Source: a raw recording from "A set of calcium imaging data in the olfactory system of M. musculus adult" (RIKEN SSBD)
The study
The authors use in vivo two-photon GCaMP imaging in adult mice to record sensory neuron cell bodies, their axon terminals in olfactory bulb glomeruli, and mitral/tufted (M/T) cell dendrites and cell bodies, comparing activity during nasal airflow and during odors.

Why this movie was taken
It is one of a series of repeated trials at different airflow rates (50, 100, 200 and 300 among the listed files) in one field, posterior3; this is rate 200 (probably mL/min), trial 2. It shows M/T cell dendrites in glomeruli of the olfactory bulb. GCaMP (variant not recorded) brightens when calcium rises. Both panels show the same 509 x 509 µm field, 1.99 µm per pixel. Left: fluorescence in gray. Right: dF/F against the mean of 0-9 s (black no change, red +30%, yellow +80%, white +150% or more, blue -25%, cyan -50%). 104 frames, 0.429 s apart, 0.0 to 44.2 s of a 45 s recording. Stimulus times are not recorded; onset at about 13 s is only inferred from other sampled trials, and the end is unknown. Frames are 3-frame running means, without motion or bleaching correction; single sniffs cannot be resolved, and fast flicker or banding may be aliasing.

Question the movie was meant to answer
Does calcium in M/T cell dendrites change during nasal airflow at this rate, and if so where, when and in which direction?

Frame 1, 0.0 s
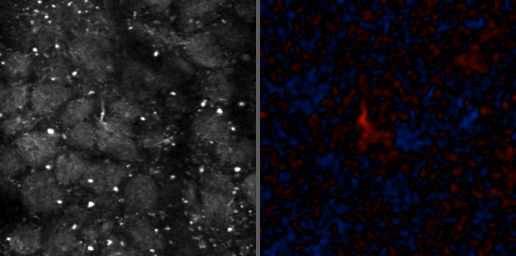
Mitral and tufted (M/T) cells, the bulb's output neurons, typically each send one apical dendrite into a single glomerulus, where it branches into a tuft. There, axons of sensory neurons expressing the same odorant receptor release glutamate onto the tuft, while periglomerular and short-axon cells shape the response through inhibition. The rounded, faintly fibrous territories, roughly 50-90 µm across and separated by darker gaps, fit glomeruli filled with GCaMP-labelled tufts. The scattered compact bright spots cannot be identified here.

The experiment asks what airflow alone does to these dendrites. In other work, sensory neurons are mechanosensitive to varying degrees, and airflow alone activates sensory axons in about half of glomeruli [PMC13116878], so airflow could excite some glomeruli, while lateral inhibition or loss of resting input could lower calcium in others.

The bulb is now in its presumed pre-stimulus state, and most glomeruli sit near their baseline, with only weak, patchy deviations close to noise. One dendrite stands out: calcium is raised by about 15-20% along a thin trunk and into the branches spreading through part of one glomerulus. This shape suggests spontaneous or breathing-driven activity in a single M/T cell or a few, rather than recruitment of the whole glomerulus. Because the reference is the 0-9 s mean, the dendrite may equally be coming down from earlier activity.

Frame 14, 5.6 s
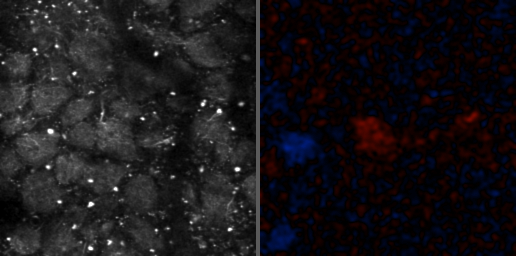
Before the inferred airflow onset, M/T tufts are already active, one glomerulus at a time. The single-dendrite signal fades almost completely within about 1 s, leaving a trace in the trunk, so it was a brief event. A neighbouring glomerulus then rises by about 12% at 2.6 s. The strongly fibrous glomerulus farther to the side is raised by 5-9% at 1.7 and 3.9 s, but lies about 8% below its mean by 5.6 s. At that moment the glomerulus containing the earlier active dendrite rises by a similar 8%, now across most of its area.

Filling a whole glomerulus suggests that many sister tufts share an excitatory drive, probably from spontaneous or breathing-linked sensory input, amplified by glutamate spillover and gap junctions among sister dendrites. The opposite change nearby could reflect lateral inhibition, but also simple decay below a mean that includes its own active moments. Without resolved sniffs, the timing may be aliased. Any airflow response must exceed these fluctuations, which are mostly under 10%.

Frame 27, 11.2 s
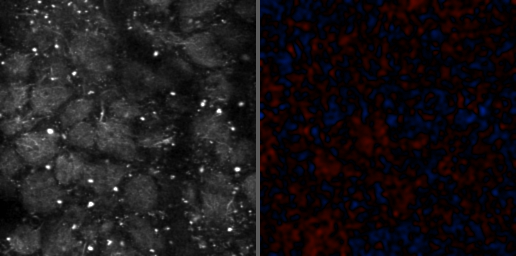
M/T tufts keep fluctuating one glomerulus at a time, still before the inferred airflow onset. The rise in the central glomerulus is largely gone by 7.3 s, so this too was brief. Meanwhile the glomerulus at the field's corner swings from about 6% below its mean at 5.6 s to 12-14% above at 6.9-7.3 s, the largest spontaneous swing so far, then dips about 5% by 9.4 s. The fibrous glomerulus recovers, falls about 7% low at 8.6 s and rises 5-10% at 9.9-10.7 s together with its neighbour. An edge glomerulus stays slightly low from 8.6 to 10.3 s.

These different schedules suggest locally varying sensory drive, though aliased breathing could contribute. Lateral inhibition from the central glomerulus now looks less necessary: at 8.6 s the fibrous one is low while the central one is also slightly low. That shared dip could reflect reduced common input or a small focus shift.

By 11.2 s only weak, patchy rises remain, so no convincing airflow response has begun.

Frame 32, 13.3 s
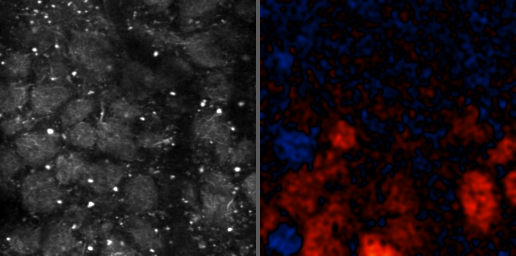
M/T tufts in several glomeruli now gain calcium together, a clear break from the earlier one-at-a-time fluctuations. At 12.9 s these glomeruli were near baseline; by 13.3 s the lower-edge one is about 27% above it, a far-side one about 20%, the small one beside the central glomerulus about 17%, and others 8-14%. The synchrony and timing fit airflow onset, probably through mechanically sensitive sensory neurons, although a strong sniff or residual odor could also provide this drive. Frame averaging blurs the onset and dilutes the first rise.

The active areas follow glomerular outlines, which argues against a general brightness or focus change. Most of the field has barely changed, but this is not yet evidence of selectivity: the responders lie mostly where the frame is probably scanned last, so they would be caught up to about 0.4 s later than quiet glomeruli scanned first. Receptor-specific latency could add to this, but cannot be read from one frame.

The fibrous glomerulus was already falling by 12.4 s, so its roughly 8% dip did not begin with this activation. The corner glomerulus drops about 8% only now; withdrawn input or lateral inhibition could do this, but its earlier swings were as large.

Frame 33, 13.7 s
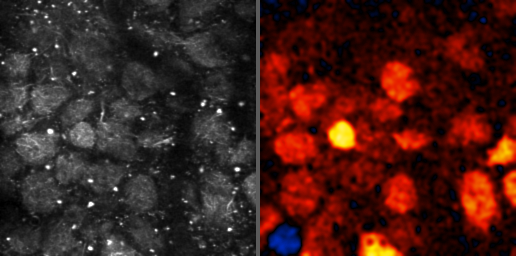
M/T tufts across most of the field are now being recruited strongly, as airflow-driven sensory input would predict. The small glomerulus beside the central one climbs from about 17% to 95% above baseline, the far-side edge and lower-edge ones reach about 60%, and several previously quiet glomeruli rise to roughly 30-40%. In each, the signal fills the glomerulus, so sister tufts probably share the drive. Frame averaging probably hides a still steeper rise.

The fibrous glomerulus reverses from about 8% below baseline to 30% above, so its dip was not lasting inhibition. The central glomerulus rises by only about 18%, although it is scanned at nearly the same moment as the small one, so this difference between them is probably real and could reflect receptor identity or local inhibition. Much of the apparent delay of the other half of the field was probably scan timing, because it has now joined.

The corner glomerulus deepens to about 13% low amid this excitation, while tissue beside it holds at about 15% above. Interglomerular inhibition could lower it, but loss of its own input fits equally: in other work, calcium decreases in M/T cells nearly always accompanied decreases in glutamate input [PMC8059884]. The weak rise between glomeruli may be out-of-focus dendritic signal.

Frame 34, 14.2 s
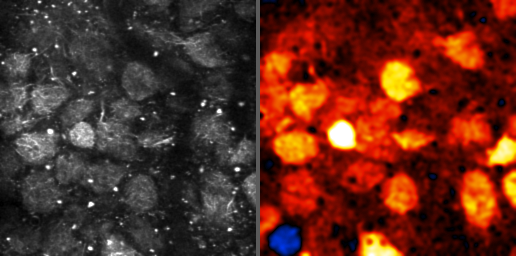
M/T tufts keep accumulating calcium, so the drive is sustained or still strengthening rather than a single brief burst, as expected if airflow keeps stimulating sensory neurons. The small glomerulus beside the central one goes from about 95% to at least 150% above baseline, the top of the dF/F display, so its true peak is unknown. The rounded glomerulus above it more than doubles to about 80%, the far-side edge one reaches about 115%, the fibrous one 65%, and the central one, weak until now, about 40%.

Glomeruli remain graded, but most share the climb: the strong one at the field's lower edge, among the early responders, also goes from about 60% to 100%. Receptor-dependent sensitivity and local inhibition could both produce the grading. A sharply bounded patch between two responding glomeruli stays near baseline, so the wider background rise is not uniform.

The corner glomerulus deepens from about 13% to 17% low. A decrease that grows while its surroundings are excited fits lateral inhibition, but lost sensory input followed by slow calcium clearance and GCaMP decay would look the same.

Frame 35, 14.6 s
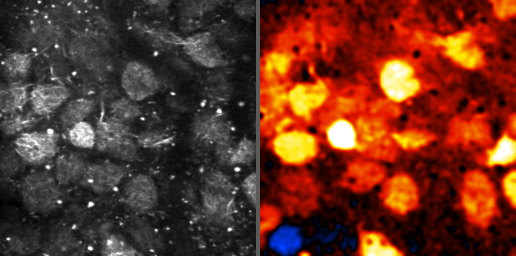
M/T tufts now diverge: many glomeruli keep accumulating calcium while a few begin to lose it. The fibrous glomerulus climbs from about 65% to 95% above baseline, the rounded one reaches about 120%, the far-side edge one 140%, and the central one about 50%, unevenly across its area. Drive to these glomeruli therefore still outpaces calcium clearance, although GCaMP's slow kinetics and frame averaging would prolong the apparent rise. The small glomerulus stays beyond the display's limit.

By contrast, the glomerulus above the corner one fades from about 30% to 20%, and the moderate one at the opposite side falls from 54% to 44%. Adapting sensory input or growing local inhibition could explain this, but these tufts lie in similar scan rows, probably scanned late, so scan timing or aliased breathing is a real alternative.

The corner glomerulus deepens to about 20% low. Tissue beside it reverses sharply, from about 14% above baseline to slightly below within one frame, so an initial excitation there is cut short. Spreading inhibition could do this, as could a brief input that simply ends.

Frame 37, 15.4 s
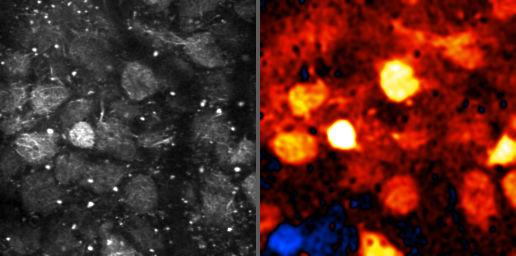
M/T tufts have passed the peak of their first response in most glomeruli, where calcium clearance now outpaces entry, slightly by 15.0 s and more steeply by 15.4 s. The fibrous glomerulus falls from about 95% to 63% above baseline, the central one roughly halves to 25%, and the one above the corner returns almost to baseline. The decline now spans the whole field, so scan-row aliasing explains it less well. Adapting sensory input, presynaptic inhibition of sensory terminals or a breathing-cycle trough could all contribute; the end of airflow cannot be excluded.

The strongest tufts lose only a little: the rounded glomerulus goes from about 124% to 114%, the far-side edge one from 142% to 122%, and the small one, still beyond the dF/F limit, has lost only about 5% of its response in the fluorescence. Their sensory drive probably lasts longer.

The corner glomerulus has levelled off at about 22% low, and the tissue beside it now dips coherently by about 10% over a glomerulus-sized area, so that decrease was not just noise. Inhibition outlasting weak excitation fits, as does lost tonic input.

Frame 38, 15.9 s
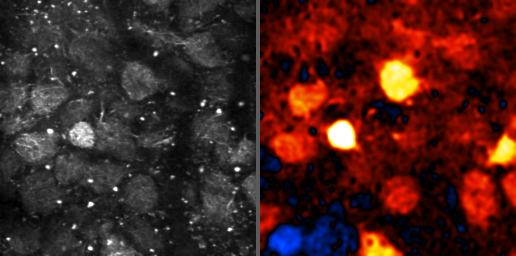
M/T tufts keep losing calcium, but each glomerulus does so at its own rate. The fibrous glomerulus falls fastest, from about 63% to 35% above baseline in one frame, steep enough that its drive may have nearly stopped and left mainly calcium clearance and GCaMP decay. The glomerulus just above it declines more slowly, to about 43%. Of the two moderate ones on the far side, one barely changes, at about 28%, which implies continuing input there, while the one nearer the centre drops from 36% to 25%.

The rounded glomerulus eases from about 114% to 102%, and the far-side edge one from 122% to 99%. The small one still exceeds the dF/F display, but its fluorescence is also falling slowly. The central glomerulus is down to about 13%.

The corner glomerulus stays about 22% low and the dip beside it persists. New shallow dips appear below the rounded glomerulus and beside the fibrous one. These could be local inhibition unmasked as excitation fades, but they are patchy and close to noise.

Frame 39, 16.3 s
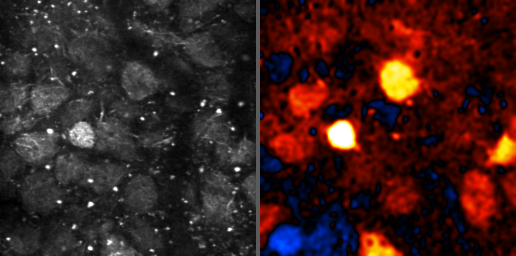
M/T tufts with weaker responses approach baseline while the strongest also lose calcium from a higher level, so the population response is narrowing to a few glomeruli. The fibrous glomerulus falls from about 35% to 23% above baseline, and the glomerulus just above it to about 30%. A broad, weakly excited territory near the upper far side roughly halves, to about 10-15%. The rounded glomerulus eases from about 102% to 91%, the far-side edge one drops faster, from 99% to 74%, and the small one, still beyond the dF/F display, keeps declining slowly in the fluorescence. Since the rounded and small ones fall more slowly than the fibrous one did, some sensory drive to them probably continues.

The shallow dips noted at 15.9 s now persist and spread, so they look less like noise. One covers a faint glomerulus-sized area near the side edge, about 5% low, and another lies below the rounded glomerulus. Lateral inhibition outlasting weak excitation fits, but withdrawn tonic input or a slight field-wide decline could do the same.

The corner glomerulus stays about 23% low. Only one of the far-side moderate responders holds steady; the one nearer the centre drops to about 15%.

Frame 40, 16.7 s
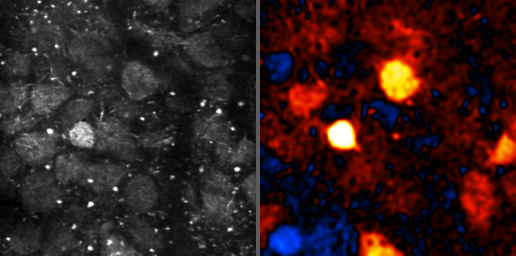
M/T tufts in the fibrous glomerulus have now lost nearly all of their response, falling from about 23% to 10% above baseline, while the glomerulus just above holds near 30%. Its steps down are shrinking from the steep loss at 15.9 s, so calcium clearance after its drive largely stopped could explain this course; inhibition need not be invoked yet.

The rounded glomerulus eases from about 91% to 84%, and the small one remains beyond the dF/F limit, though it has lost about a fifth of its peak response in the fluorescence. Such strong remaining signals suggest that airflow has not ended; input to the weaker glomeruli has more likely adapted or been suppressed. The strong glomerulus at the far side edge falls from 74% to 54%, losing calcium much faster than the rounded one although it peaked higher, and the moderate one nearer the centre fades to about 8%.

The faint glomerulus near the opposite edge deepens to about 10% below baseline and now fills its outline. That glomerular shape favours a real calcium decrease there over a field-wide decline. The corner glomerulus is unchanged.

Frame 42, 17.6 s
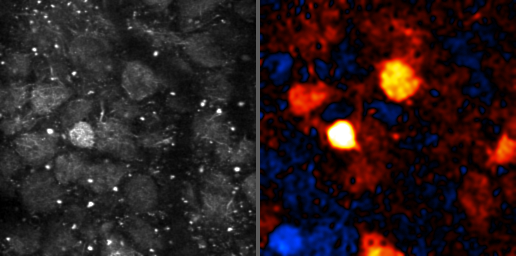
M/T tufts keep losing calcium, and the decline now includes even glomeruli that had held on. The rounded glomerulus eases from about 84% to 73% above baseline, the lower-edge one from 56% to 42%, the far-side edge one levels off near 43%, and the moderate far-side glomerulus halves from about 22% to 11%. Their sensory drive is probably adapting or increasingly inhibited; a fading stimulus is possible. The small glomerulus still exceeds the dF/F display but has lost nearly a third of its peak response in the fluorescence, so input to it is weakening rather than constant.

The fibrous glomerulus crosses its baseline into a shallow, patchy dip of about 3%, within its earlier fluctuations. Its neighbour just above stays near 30%, so the decline is not uniform. New shallow dips in the upper far side are close to noise, and bleaching could contribute.

The faint edge glomerulus stays about 8-10% low and the corner glomerulus about 23% low, so both decreases are holding. Inhibition or lost resting input could keep them low. The central glomerulus regains a weak signal of about 12%, too small to call a second response.

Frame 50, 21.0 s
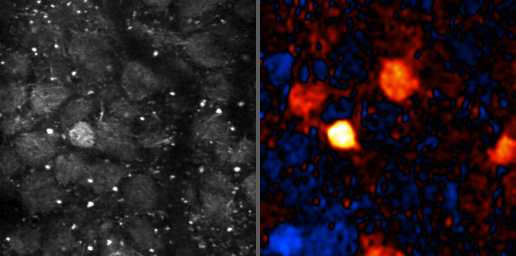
M/T tufts in the strongest glomeruli now decline slowly. The small glomerulus drops just below the dF/F limit from about 19 s, reaching about 137% by 21.0 s and continuing a fall already visible in the fluorescence since about 15 s. The rounded one eases from about 73% to 43% above baseline, and the lower-edge one roughly halves. The fibrous glomerulus earlier lost its calcium within about 2 s, so clearance alone should act faster than this. Weakening but continuing sensory drive fits better than an abrupt end of airflow; in other work, odor habituation at this level mainly reflected receptor-neuron adaptation [PMC4585128], although presynaptic inhibition could add to it.

Several far-side and lower-edge glomeruli instead rebound together: the moderate far-side one rises from about 10% to 20% by 19.3 s and falls to 7% by 20.6 s, its edge neighbour goes from 10% to 23% and back by 20.2 s, and the lower-edge and far-side edge ones gain a few percent. Shared input must therefore fluctuate, probably with breathing seen through slow sampling.

The central glomerulus's weak signal fades. The fibrous one stays about 3-6% low, the faint edge one about 10% and the corner one 22%. Lasting inhibition or lost resting input fits these decreases; bleaching could deepen the shallow ones.

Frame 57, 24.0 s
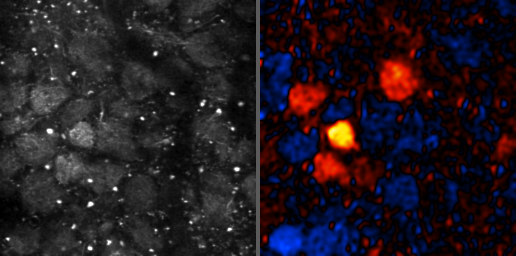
M/T tufts in the remaining strong responders lose calcium together while two neighbouring glomeruli switch on, so the drive is changing abruptly rather than fading. Between 23.2 and 24.0 s the small glomerulus falls from about 108% to 80%, the rounded one from 44% to 32%, the far-side edge one from 26% to 11% and the lower-edge one from 28% to 6%. Shared, nearly simultaneous falls suggest a common loss of sensory input, and an end of airflow is the likeliest cause; trials repeated at this rate show the same step at the same time.

Just before, input had pulsed again: the lower-edge glomerulus rose from about 21% to 35% by 22.7 s, and a far-side one from 7% to 16%, as at 19.3 s.

Just below the small glomerulus, one of the pair rises from near baseline at 23.2 s to about 31% by 24.0 s, and its neighbour reaches only about 10%. An off response or release from inhibition could cause this; spontaneous input is less likely given the timing. The glomerulus above the fibrous one stays near 24%.

The fibrous glomerulus deepens to about 9% below baseline and fills its outline. With shallower dips in the central one and another below it, this makes inhibition or lost resting input likelier than uniform bleaching. The corner glomerulus stays about 21% low.

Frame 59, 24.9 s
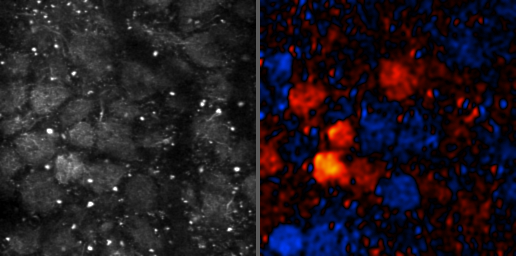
M/T tufts now switch dominance between two adjacent glomeruli. The small glomerulus falls from about 80% to 27% above baseline in under 1 s, much more steeply than its earlier slow decline, so its drive has probably nearly stopped, leaving clearance to dominate. The glomerulus just below keeps rising, from about 31% to 54%, while its paired neighbour reaches only about 14%, so the two share the burst unequally.

The rounded glomerulus also falls, to about 19%, and the far-side edge one drops slightly below baseline. Together with the lower-edge loss at 24.0 s, these falls make an end of airflow the likeliest explanation, whereas adaptation should not strike so many glomeruli at once. The lower glomerulus's rise then fits an off response or release from inhibition. Off responses to odor are known in juxtaglomerular neurons [PMC3578271], which could shape it, and the same glomerulus rises at this time in repeated trials, which argues against spontaneous input.

The fibrous glomerulus is recovering toward baseline, and a patch at the near side edge rises to about 10%. The corner glomerulus begins to recover, from about 21% to 18% low, so its calcium starts back up about a second after the excitation falls, consistent with release from airflow-linked suppression.

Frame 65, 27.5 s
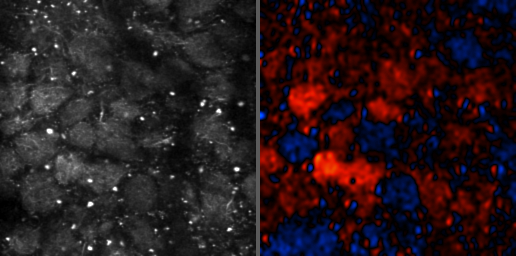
M/T tufts across the field are settling, but local activity persists. The small glomerulus falls to about 20% above baseline at 25.3 s, rebounds to 30% by 26.2-26.6 s, then drops to about 12% by 27.5 s. Clearance alone would not reverse, so some input returned briefly, probably spontaneous or breathing-linked.

In the pair below it, one tuft population eases from about 54% to 35%, while its neighbour rises from 14% to about 25% by 25.7-26.2 s and stays there. Different input or inhibition could explain the delay. Another small glomerulus, between the rounded and central ones, switches on from 25.7 s and reaches 20%, as the rounded one fades to 13%. Both late risers follow the presumed airflow end, so rebound from inhibition or an off response fits, though spontaneous input could contribute.

The corner glomerulus recovers steadily, from about 18% to 7% low, and the faint edge one rises from about 12% low to nearly 10% above baseline, consistent with inhibition lifting or resting input returning. The fibrous one stays about 5-8% low, so recovery is not field-wide.

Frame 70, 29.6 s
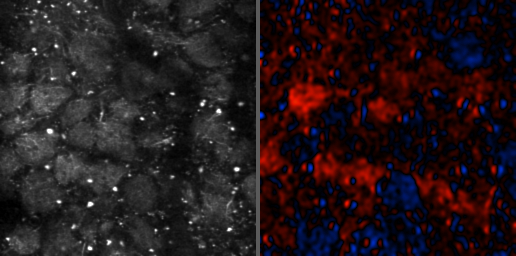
M/T tufts continue to settle as both raised and lowered calcium move toward baseline. The small glomerulus loses its last 12% by about 28.7 s. In the pair below it, the stronger population, already declining, plateaus near 33% until 28.3 s while its neighbour peaks at about 29%; both then fade together to about 16%. Their shared fall suggests a common loss of drive, despite their unequal onset.

Inhibition may also be lifting, or resting input returning: the fibrous glomerulus reaches baseline by 28.7 s, then slips slightly, and the central one recovers at 29.2 s. The fibrous recovery begins while the pair is still raised, so release from that pair's inhibition explains it poorly. The corner glomerulus crosses its baseline at about 29 s and is about 6% above by 29.6 s, while tissue beside it and the glomerulus below the central one stay about 6% low.

Local excitation still persists. The glomerulus above the fibrous one remains near 20%, and lower far-side tufts hold at about 10%, without strengthening. Spontaneous or breathing-linked input, or slow decay of the off-linked activity, could sustain them, so they do not require continuing airflow.

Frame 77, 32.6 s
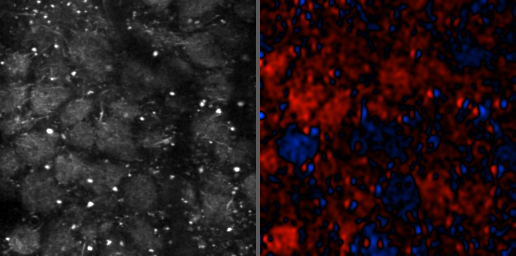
M/T tufts are returning to independent local fluctuations, but the corner glomerulus does more than return. About 22% low through most of the response, it climbs from about 4% above baseline at 30.5 s to 20% above by 32.6 s, while the dip beside it fills in. This exceeds its largest earlier swing. Rebound after airflow-linked suppression or a strong return of resting input could each explain the overshoot; trials repeated at this rate also show raised calcium here after the response.

The fibrous glomerulus falls again to about 8% low at 30.0 s and stays near 5-10% low, so its recovery at 28.7 s was temporary. Its neighbour above fades to about 10% by 30.9-31.3 s, then regains about 18% at 32.2 s as the faint edge glomerulus rises to almost 20% and the rounded one to about 10%. The fibrous dip precedes that burst and persists when the neighbour is weak, so inhibition from these glomeruli explains it poorly. Their joint rise suggests shared input, although aliased breathing remains possible.

The pair below the small glomerulus fades to about 5%, as its late drive ends.

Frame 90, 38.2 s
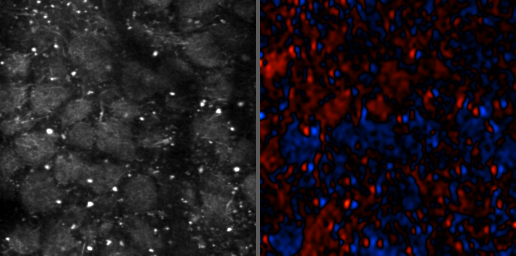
M/T tufts are again fluctuating glomerulus by glomerulus, with no field-wide response, much as before stimulation. The corner glomerulus stays about 23% above baseline until 33.5 s, drops to 5% by 35.2 s, rises again to about 19% at 36.9 s, then falls to about 5% below by 38.2 s as the tissue beside it rises modestly. Its swings therefore ride on a raised average, unlike before stimulation. Rebound excitability or restored resting input could raise that average, while local input adds the swings.

The rounded glomerulus reaches about 10% at 37.3 s, together with a small one beside it and the faint edge glomerulus at about 15%, while the one above the fibrous glomerulus fades below 10%, so their shared drive was temporary. From 35.2 s the central glomerulus and the small one, the strongest responder, lie only about 2-5% below baseline. Reduced resting input or lasting inhibition could cause this, but bleaching or slight tissue displacement could too. The fibrous glomerulus fluctuates between about 2% above and 8% below baseline, possibly with aliased breathing. The upper far-side dip, about 5%, lifts briefly near 36.9 s, which argues against bleaching there.

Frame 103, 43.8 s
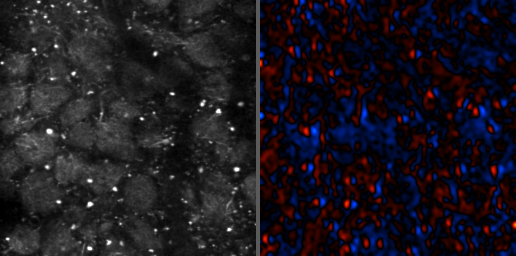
M/T tufts end the trial with small local fluctuations and no second field-wide response. The rounded glomerulus and the one above the fibrous one rise together to 7-9% above baseline by 39.0-39.5 s, then fade by 43.8 s, probably with spontaneous or breathing-linked input. The fibrous glomerulus rises to about 11% above baseline at 39.5 s, then falls to about 8% low by 42.5 s, which argues against bleaching or fixed inhibition. The corner glomerulus again swings from about 5% low to 11% high by 39.9 s and settles near baseline.

The central glomerulus stays about 5% low. Reduced resting input, inhibition or bleaching could explain it, but paired rises and falls across its trunk and nearby spots fit a slow sideways drift of about 1.6 µm over the trial, so little biology should be read into it.

Across this trial, calcium rose in many glomeruli near the inferred airflow onset and decayed at different rates. The corner decrease was the clearest opposite response, and its recurrence at the same time in repeated trials separates it from ongoing fluctuations.

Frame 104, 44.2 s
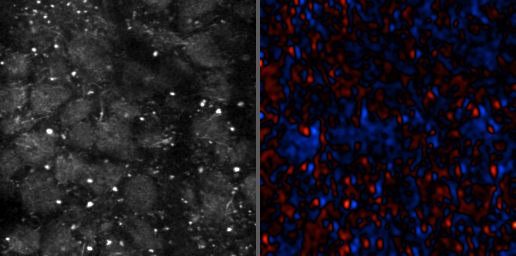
M/T tufts across most of the field barely change in this last step, so the trial ends without a second shared response. The exception is the fibrous glomerulus, where calcium slips from a patchy dip of about 4% to a more even 8% below baseline that now fills most of its outline. The paired rises and falls at nearby bright spots and along the central trunk stay almost the same, so the tissue is probably still slightly displaced but not moving further, and new movement explains this dip poorly.

No neighbouring glomerulus gains calcium at the same time, so there is no visible source of lateral inhibition. A pause in resting or breathing-linked sensory input is a likelier guess, since this glomerulus has dipped and recovered repeatedly, including before the inferred airflow onset. However, this single step is similar in size to its usual fluctuations, and aliased breathing could produce it. The central glomerulus stays about 5% low.

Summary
Sensory neuron axons excite M/T cell tufts within glomeruli, while local interneurons shape calcium entry. Before 13 s, glomeruli fluctuated separately, mostly by less than 10%; at 0.0 s, calcium was raised along one dendrite and its branches. From 13.3 s, calcium rose across many glomeruli, filling their outlines, probably because airflow activated sensory neurons. Most peaked near 14.2-15.0 s: the fibrous glomerulus reached about 95% above baseline, the rounded one 124% and the far-side edge one 142%, while the small one exceeded the 150% display limit. Detector offset was not subtracted, so true changes are probably larger.

Responses then separated. The fibrous glomerulus was back at baseline by about 17.4 s, but the small one stayed near the limit until about 19 s, although its fluorescence was already declining. Adaptation and inhibition could both contribute. The corner glomerulus fell from 13.3 s, deepened to about 22% low by 15.0 s and stayed there until about 24 s. From 23.2 s the remaining responders dropped together as a neighbouring pair rose, probably because airflow ended. The corner glomerulus recovered from 24.5 s and overshot to about 20% above baseline at 32.6 s. Independent fluctuations then returned, and no second field-wide response followed.

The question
The movie answers this largely. Calcium clearly changes around the inferred airflow onset: between 12.9 and 14.6 s it rises across much of the field, most strongly in the small glomerulus beside the central one, then the far-side edge, rounded and lower-edge glomeruli. The 14.6 s frame shows this best; 16.7 s shows the response narrowing. Differences in onset across the field mostly follow the scan and should not be read as latencies. The clearest decrease is in the corner glomerulus, at 15.4 and 16.7 s; it recurs in the other three trials at this rate, which the earlier spontaneous swings do not. Shallow later dips are less certain. Without stimulus times, a no-airflow control or resolved sniffs, airflow remains the probable cause. Its end is best placed near 23.2-23.6 s, where the same step recurs in repeats.

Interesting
1. The corner glomerulus fell while its surroundings rose, then overshot. Over 14.6-23.6 s it averaged 21-24% low in all four trials at this rate, and about 15% low in one trial at rate 50. Confidence is high that the decrease is real, low for its cause. Lateral inhibition and lost sensory input both fit; in odor work, M/T calcium decreases nearly always came with reduced glutamate input [PMC8059884]. Imaging glutamate or sensory terminals here, with local GABA-receptor block, would separate these.

2. Glomeruli excited together kept their calcium for very different times: the fibrous one lost its response in about 3 s, while the small one stayed above 100% for over 9 s. In one trial at rate 50 the small one instead fell to 50% by about 19 s. Receptor adaptation or presynaptic inhibition could differ between glomeruli and with airflow. Confidence is high in the difference, low in the mechanism. Imaging terminals and tufts together, with GABA-B block and timed airflow, would test this.

3. The pair below the small glomerulus switched on at 23.2-24.9 s as the small one faded. The stronger member rises at 23.3-23.7 s in all six trials examined, including the rate-50 trial in which the small one had already faded, so release from the small one's inhibition explains it poorly. An off response, or release from inhibition by other cells, fits better. Confidence is high that the rise is time-locked, moderate that it follows airflow offset. Varying airflow duration while recording valve timing and breathing would show whether the rise follows offset.

